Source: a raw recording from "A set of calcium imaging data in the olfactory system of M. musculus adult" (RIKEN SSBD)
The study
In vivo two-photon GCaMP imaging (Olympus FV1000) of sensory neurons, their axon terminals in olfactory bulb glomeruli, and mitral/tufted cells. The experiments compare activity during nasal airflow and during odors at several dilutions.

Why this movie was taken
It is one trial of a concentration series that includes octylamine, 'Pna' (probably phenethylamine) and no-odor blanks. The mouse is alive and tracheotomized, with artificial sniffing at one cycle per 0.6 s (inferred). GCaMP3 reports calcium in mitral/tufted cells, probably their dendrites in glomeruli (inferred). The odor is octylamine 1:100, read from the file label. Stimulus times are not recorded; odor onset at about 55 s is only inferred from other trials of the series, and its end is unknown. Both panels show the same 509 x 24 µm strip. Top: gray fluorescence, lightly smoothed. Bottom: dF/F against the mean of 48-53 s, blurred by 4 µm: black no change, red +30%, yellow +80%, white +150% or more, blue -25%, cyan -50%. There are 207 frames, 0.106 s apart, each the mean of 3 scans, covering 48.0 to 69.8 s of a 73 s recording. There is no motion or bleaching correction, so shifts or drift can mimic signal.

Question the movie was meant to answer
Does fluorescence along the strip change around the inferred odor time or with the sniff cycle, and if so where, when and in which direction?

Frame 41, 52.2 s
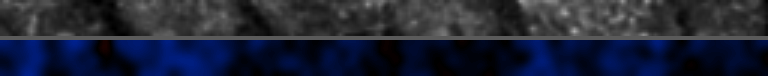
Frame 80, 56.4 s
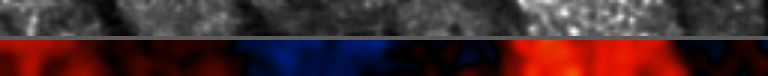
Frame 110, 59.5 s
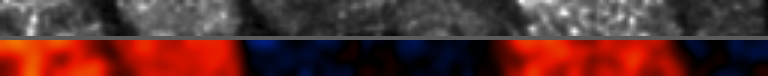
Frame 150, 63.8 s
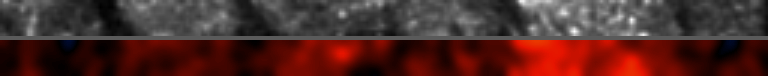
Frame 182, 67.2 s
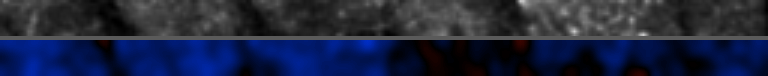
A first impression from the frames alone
Strong responses at both apparent odor onset and offset, with a weaker response between, while a neighbour responds steadily. Frames: the brightest glomerulus surges at 56.7-57.3 s and sags by 58.6 s. It surges again at about 62.0-62.6 s, while the first glomerulus is collapsing; the second does the same more weakly. The first instead holds or grows through the middle and then falls within about 1 s. Simple adaptation predicts no second peak as drive falls. Inference: concentration may pass twice through a range that excites these tufts best, with the full dose engaging presynaptic or periglomerular inhibition or driving sensory neurons toward depolarization block. Rebound from inhibition or a flow change at the valve are alternatives. The earlier notes say the blank trial lacks the fast twin surges in the brightest, which argues against flow alone.

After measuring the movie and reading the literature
One smell, two bursts: at start and end
During one strong odor puff, one cluster of smell-relay nerve endings in a mouse's brain lit up at the apparent start, dimmed to about a third while a neighbouring cluster stayed bright, and lit up again as that neighbour faded; this was seen in one trial only.

Mitral and tufted cells carry the output of each glomerulus. In one trial of strong octylamine, neighbouring glomeruli followed the same apparent odor pulse differently. The first (G1) built to about +90% and then fell. The brightest (G5) rose to +112%, sagged to about +30%, crept to about +50%, and surged again to +110% as G1 fell. G2 did so weakly and G6 clearly but small; G3 was suppressed and then rose. The twin surge survives averaging over exactly one sniff and is present in both halves of the strip; motion and clipping do not explain it. The observation stands, but no other octylamine trial could be opened, and 0 of 3 Pna trials and 0 of 1 blank show it in G5.

The test that went against the interpretation comes first. If falling concentration passes back through a preferred range, Pna 1:100 should also re-excite G5. It does not. Slow clearance, suggested by G1 still at +91% at 65 s, or lasting adaptation could hide it, but that is inference.

Other results support part of the idea. G5 keeps about two thirds of its response in 2 of 2 dilute Pna trials, and about a quarter in the strong one. G3 is clearly suppressed in 2 of 2 strong trials and hardly in 2 of 2 dilute ones. This fits output curtailed at high dose, as known from separate doses (PMC11908152). With one trial per dose, it remains an association.

Three more measurements weaken the story. G1 turns on first and off first, so offset is not onset reversed. G3 rises at offset in 4 of 4 odor trials, even with little suppression. At 67-70 s, G5 and G4 rise again by 10-15 points with no known stimulus.

Valve effects deserve more weight than the first reader gave them. In the blank four glomeruli respond, and G1 peaks at the off switch in 2 of 2 dilute trials. Yet the blank drives G5 as one slow hump, and subtracting it leaves both surges. The blank is brighter and slightly displaced, so this control is imperfect.

I favour release from dose-dependent inhibition as octylamine clears, at about 40%. The cause is untested: no inhibition was blocked, no input imaged, no odor measured. OFF responses, rebound and concentration-step cells are known. What may be new is one glomerulus marking both edges of one pulse, pending repeats; the source paper was not found. The decisive test is octylamine repeated across doses with a measured odor trace and sensory terminals imaged alongside.

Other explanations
1) Rebound from inhibition without a preferred concentration (about 20%). For: in Pna 1:100, G2, G3, G4 and G6 rise at offset (47, 26, 32, 15%). Against: G5 is still about +30% at its lowest and its second surge equals the first. Overlaps with the favoured view.
2) Flow or pressure change at the valve, or a contaminated line (about 20%). For: the blank is active: G3, G4, G5, G6 rise to 30, 49, 52, 24%; G1 has blips near both switches (20, 5%); G1 peaks at the off switch in 2 of 2 dilute Pna trials (94, 74%). Against: G5 in the blank is one slow hump, and octylamine G5 minus blank G5 still has two surges (70, 64, then -19, then 74, 115). That subtraction assumes addition. The blank was also brighter (1.3-1.8 times) and displaced by 4.4 display pixels, so it is an imperfect control.
3) Sensory-neuron block or receptor antagonism at full dose (about 10%): fits the dose effect; input was not imaged.
4) A spontaneous slow change of state coinciding with offset (about 5%): the late shifts at 67-70 s show that such changes occur, but they are smaller (12% against 110%).
5) Simple adaptation alone (under 5%): no second rise expected.
6) Motion, clipping, sniff/frame beating, spill: tested, not the cause.

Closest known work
Nearest: PMC11908152 (opened, passages). Mitral/tufted glomeruli in awake mice; nearly half rise then fall with dose, modelled by interglomerular inhibition and strongest in the most sensitive glomeruli. Same: weaker sustained G5 output at high dose, suppressed neighbours. Differs: response size across separate doses, and the drop there is 'not a rapid adaptation'; here the first sniffs are large and the drop takes 1-2 s. Left as new: both edges of one pulse marked by one glomerulus, in one trial.
PMC3578271 (opened, passages): OFF responses, and rebound firing in 4 of 7 inhibited juxtaglomerular neurons. Same: offset excitation. Differs: interneurons; the passages show no cell with both peaks.
PMC6397952 (opened, passages): mitral/tufted cells that signal concentration steps up or down. Differs: selective for one direction; G5 responds at both. A glomerular signal pooling both kinds of cell could look like G5 (inference).
PMC8127944 (opened, passages): glomeruli in plumes; cites rebound in tufted cells and leaves onset and offset out of its correlation.
PMC7335155 and PMC4585128 (abstracts only): receptor antagonism; habituation from reduced input.

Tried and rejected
Averaging and projection: each frame averages 3 scans, about a sixth of a sniff, so sniff timing is blurred, but a mean over exactly one sniff keeps both surges. The data are one plane, not a projection. Contrast: measured from the gray panel, not the colour scale; 8-bit clipping can only hide surge height. Excerpt: 48-69.8 s of 73 s; it cannot create the surges, but earlier spontaneous events are unseen. Dark offset was not subtracted, which lowers dF/F.
Motion, spill into G6 and beating: rejected. Sniff-phase change during the second surge: none clear in G5 (280-297 degrees).
Dropped: the match of octylamine offset to Pna onset (r 0.90) is G5 alone and falls to -0.16 without it. The 0.97 match of surge maps within G5 is weak evidence, as brightness is shared and surge-to-middle is already 0.81. Contradicted: that every fall from high dose re-excites G5.

